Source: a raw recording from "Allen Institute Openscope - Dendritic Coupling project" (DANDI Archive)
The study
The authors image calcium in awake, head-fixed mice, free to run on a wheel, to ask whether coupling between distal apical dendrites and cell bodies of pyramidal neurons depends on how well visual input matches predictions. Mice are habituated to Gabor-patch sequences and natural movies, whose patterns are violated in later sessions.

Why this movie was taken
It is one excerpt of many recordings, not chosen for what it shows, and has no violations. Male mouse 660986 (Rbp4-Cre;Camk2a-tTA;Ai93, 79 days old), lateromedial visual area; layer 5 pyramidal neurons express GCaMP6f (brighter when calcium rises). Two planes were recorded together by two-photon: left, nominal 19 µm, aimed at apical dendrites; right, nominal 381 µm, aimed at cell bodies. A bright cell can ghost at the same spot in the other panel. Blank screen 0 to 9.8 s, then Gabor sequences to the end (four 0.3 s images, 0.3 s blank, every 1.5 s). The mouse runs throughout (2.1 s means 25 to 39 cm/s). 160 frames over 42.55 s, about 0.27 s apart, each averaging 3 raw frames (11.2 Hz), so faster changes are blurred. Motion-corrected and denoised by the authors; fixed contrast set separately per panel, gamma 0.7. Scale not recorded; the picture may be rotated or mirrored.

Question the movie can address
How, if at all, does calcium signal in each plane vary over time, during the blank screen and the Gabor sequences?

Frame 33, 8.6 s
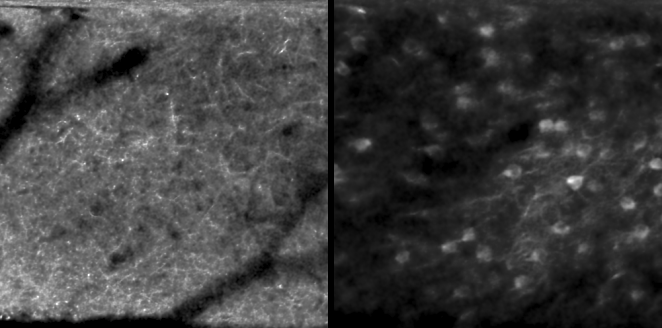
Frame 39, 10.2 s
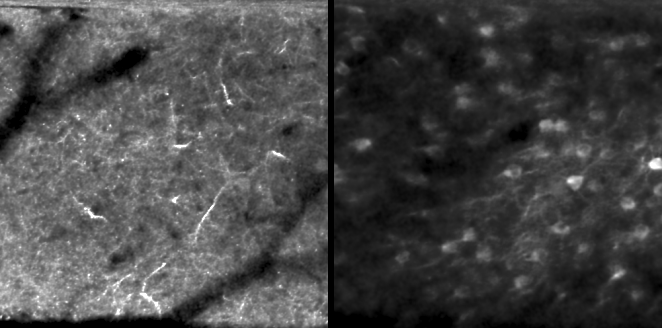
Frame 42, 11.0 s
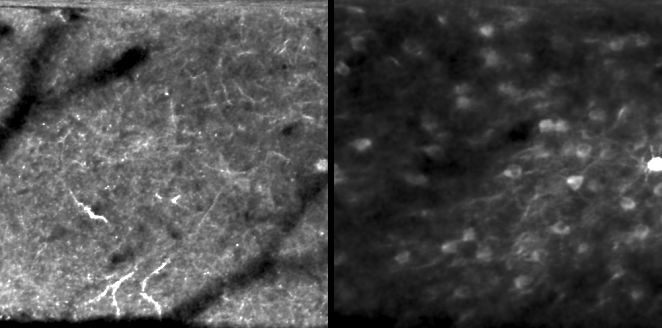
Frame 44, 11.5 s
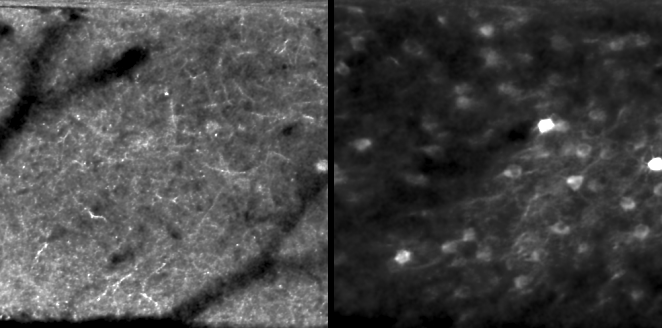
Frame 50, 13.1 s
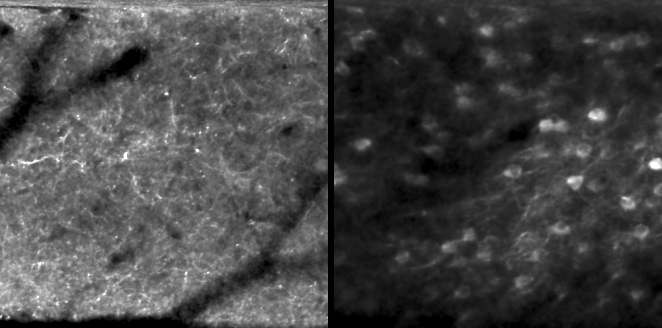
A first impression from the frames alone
The largest tuft event of the movie follows the first Gabors and is not repeated in size by 21 later sequences. Seen: the tuft plane is nearly silent late in the blank. By 10.2 s, about 0.4 s after the first onset, at least half a dozen separated dendritic stretches are bright, and they then split into a transient and a persistent group. The deep plane shows only one clearly surging soma. Earlier analysis in the summary puts the area at nearly twice any other event, with a jump in the same mouse two days earlier but not in two other mice. Inference: apical tufts may signal the transition from blank to patterned input (novelty or contrast onset) and adapt within one sequence, while most imaged somata do not join. A spontaneous group event is the alternative, since smaller ones occur in the blank.

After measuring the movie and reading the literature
Cortex brightens when patterns replace blank screen
When the first patterns replaced a blank screen, calcium rose in both the dendrite layer and the cell-body layer of this mouse's visual cortex in 2 of 2 recorded transitions, an ordinary-looking stimulus-onset response not seen in two other mice, with bright dendrites that probably belong to only a few cells.

What could not be tested comes first: each Gabor clip has one transition, pupil is unavailable, and novelty cannot be separated from contrast onset. Two other mice show no onset step, so the claim covers 2 of 2 transitions in one mouse and 2 of 4 overall.

The event is real. The late blank is quiet, and within about 0.4 s of the first Gabors many dendritic stretches brighten. The first sequence has the largest active area of 27 windows at 4 of 4 thresholds. Its size was overstated: an event already running at clip start, in the blank, reaches 2160 pixels against 2755.

The stretches are not a crowd of independent tufts. Of 10 large ones, four share a transient course, five a longer two-peaked course and one stands apart, stable from r>0.6 to r>0.8. Branches of one layer 5 tuft correlate near 0.92 (PMC6974354), so I infer that about two or three neurons made most of the bright area. Nine of 10 did not fire comparably again; one was brighter in the blank.

The population-wide part is the dim background. With event pixels removed, it steps up at onset in both planes, the largest measured step of the clip in each. About three somata also surge. Tuft-to-deep bleed is about 2%, lateral motion negligible, and vessels rise less than tissue. Denoising and frame averaging could alter shape and latency, but are unlikely to create a step at stimulus onset.

The same mouse two days earlier shows the same rank-1 step in both planes, though running began near onset; in the main movie running was steady. In its natural-movie session, tuft steps follow 5 of 5 scene starts. Against this reading, background at clip start is already 73-76% of the onset level without Gabors, and the largest natural-movie step follows no scene start. In the earlier session the second sequence, not the first, recruited the most bright tuft area. The decline lasts several sequences, so adaptation 'within one sequence' is wrong.

I commit, at about 80% for this mouse, to an ordinary blank-to-pattern response shared by the tuft and deep planes. The nearest known result is the sister V1 data descriptor with the same stimulus design and Cre line, which states that gray-to-Gabor onsets give aligned transients and captions a figure of them (PMC10192216). No paper for this dandiset was found. What remains new is area LM with both planes at once in one mouse. Testing tuft weighting needs all transitions across sessions and mice, with pupil and running regressed out.

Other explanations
Likelihoods overlap slightly, as causes may combine.
1. Spontaneous group event coinciding with onset: about 10%. For: the blank event at clip start (2160 px; background 73-76% of onset), and an unlocked step of 81.5 raw units in the natural-movie clip. Against: rank-1 steps in 2 of 2 sessions and both planes. The clip-start event could itself follow whatever preceded the excerpt; untestable. For WHICH tufts fired, chance cannot be excluded.
2. Tuft-specific novelty or prediction signal that most somata do not join: about 5%. Against: deep background steps up too, about three somata surge. For: bright area ranks 1 in the tuft plane but 2-8 in the deep plane.
3. Running or arousal as sole cause: about 5%. Main mouse runs steadily; replicate confounded (2 cm/s in the bin spanning onset, then 9). No pupil data.
4. Light leak, focus shift or crosstalk: about 3%. Vessels rose less than tissue (31 vs 88 raw units tuft, 27 vs 42 deep); the rise decays over sequences and is absent in other mice; lateral shift and bleed small. A small axial shift is not excluded.

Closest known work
Nearest: PMC10192216 (opened in passages). Same Gabor sequence design, same Cre line, L5 tufts at 20 um and somata at 375 um, gray-to-Gabor transients in ROI means. Left as new: area LM, both planes at once, in one mouse.
PMC6974354 (passages): L5 tuft branches of one neuron r=0.92; visual stimulation and running raise tuft signal; soma-tuft coupling unchanged. V1, gratings, no first-sequence test.
PMC5519560 (passages): visual stimulation drives coherent neuropil more reliably than somata, V1 L2/3.
PMC10860604 (passages): dendrites vs somata with Gabor violations; a different comparison.
PMC10724159 (abstract only): adaptation in V1 populations; general.

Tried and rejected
Four area thresholds: rank holds in the main movie, size ratio does not; in the earlier session the first window ranks 2-5, since the second sequence is larger. Lateral motion, crosstalk, light leak: rejected. Tuft-only reading and one-sequence adaptation: rejected by the deep step and the multi-sequence decline. 1.5 s locking in the main movie is weak (94-96th percentile), not relied on. A side check found one soma (y 256, x 68) tracking one tuft stretch at r=0.80 (n=1, not a location match): possibly one cell. My first reading that scene starts give no special steps was wrong and is corrected from a check.
Data handling: each frame averages 3 raw frames, so order within 0.27 s is blurred and latency is approximate; 8-bit display quantises background in steps of a few raw units, smaller than the main rises; the authors' denoising can smear activity in time and space, and raw frames were unavailable to test it. Averaging does not align changes to a stimulus, so it is unlikely to make the onset step, but denoising could affect its shape, the vessel rise and segment correlations. Excerpting hides what preceded 0 s.

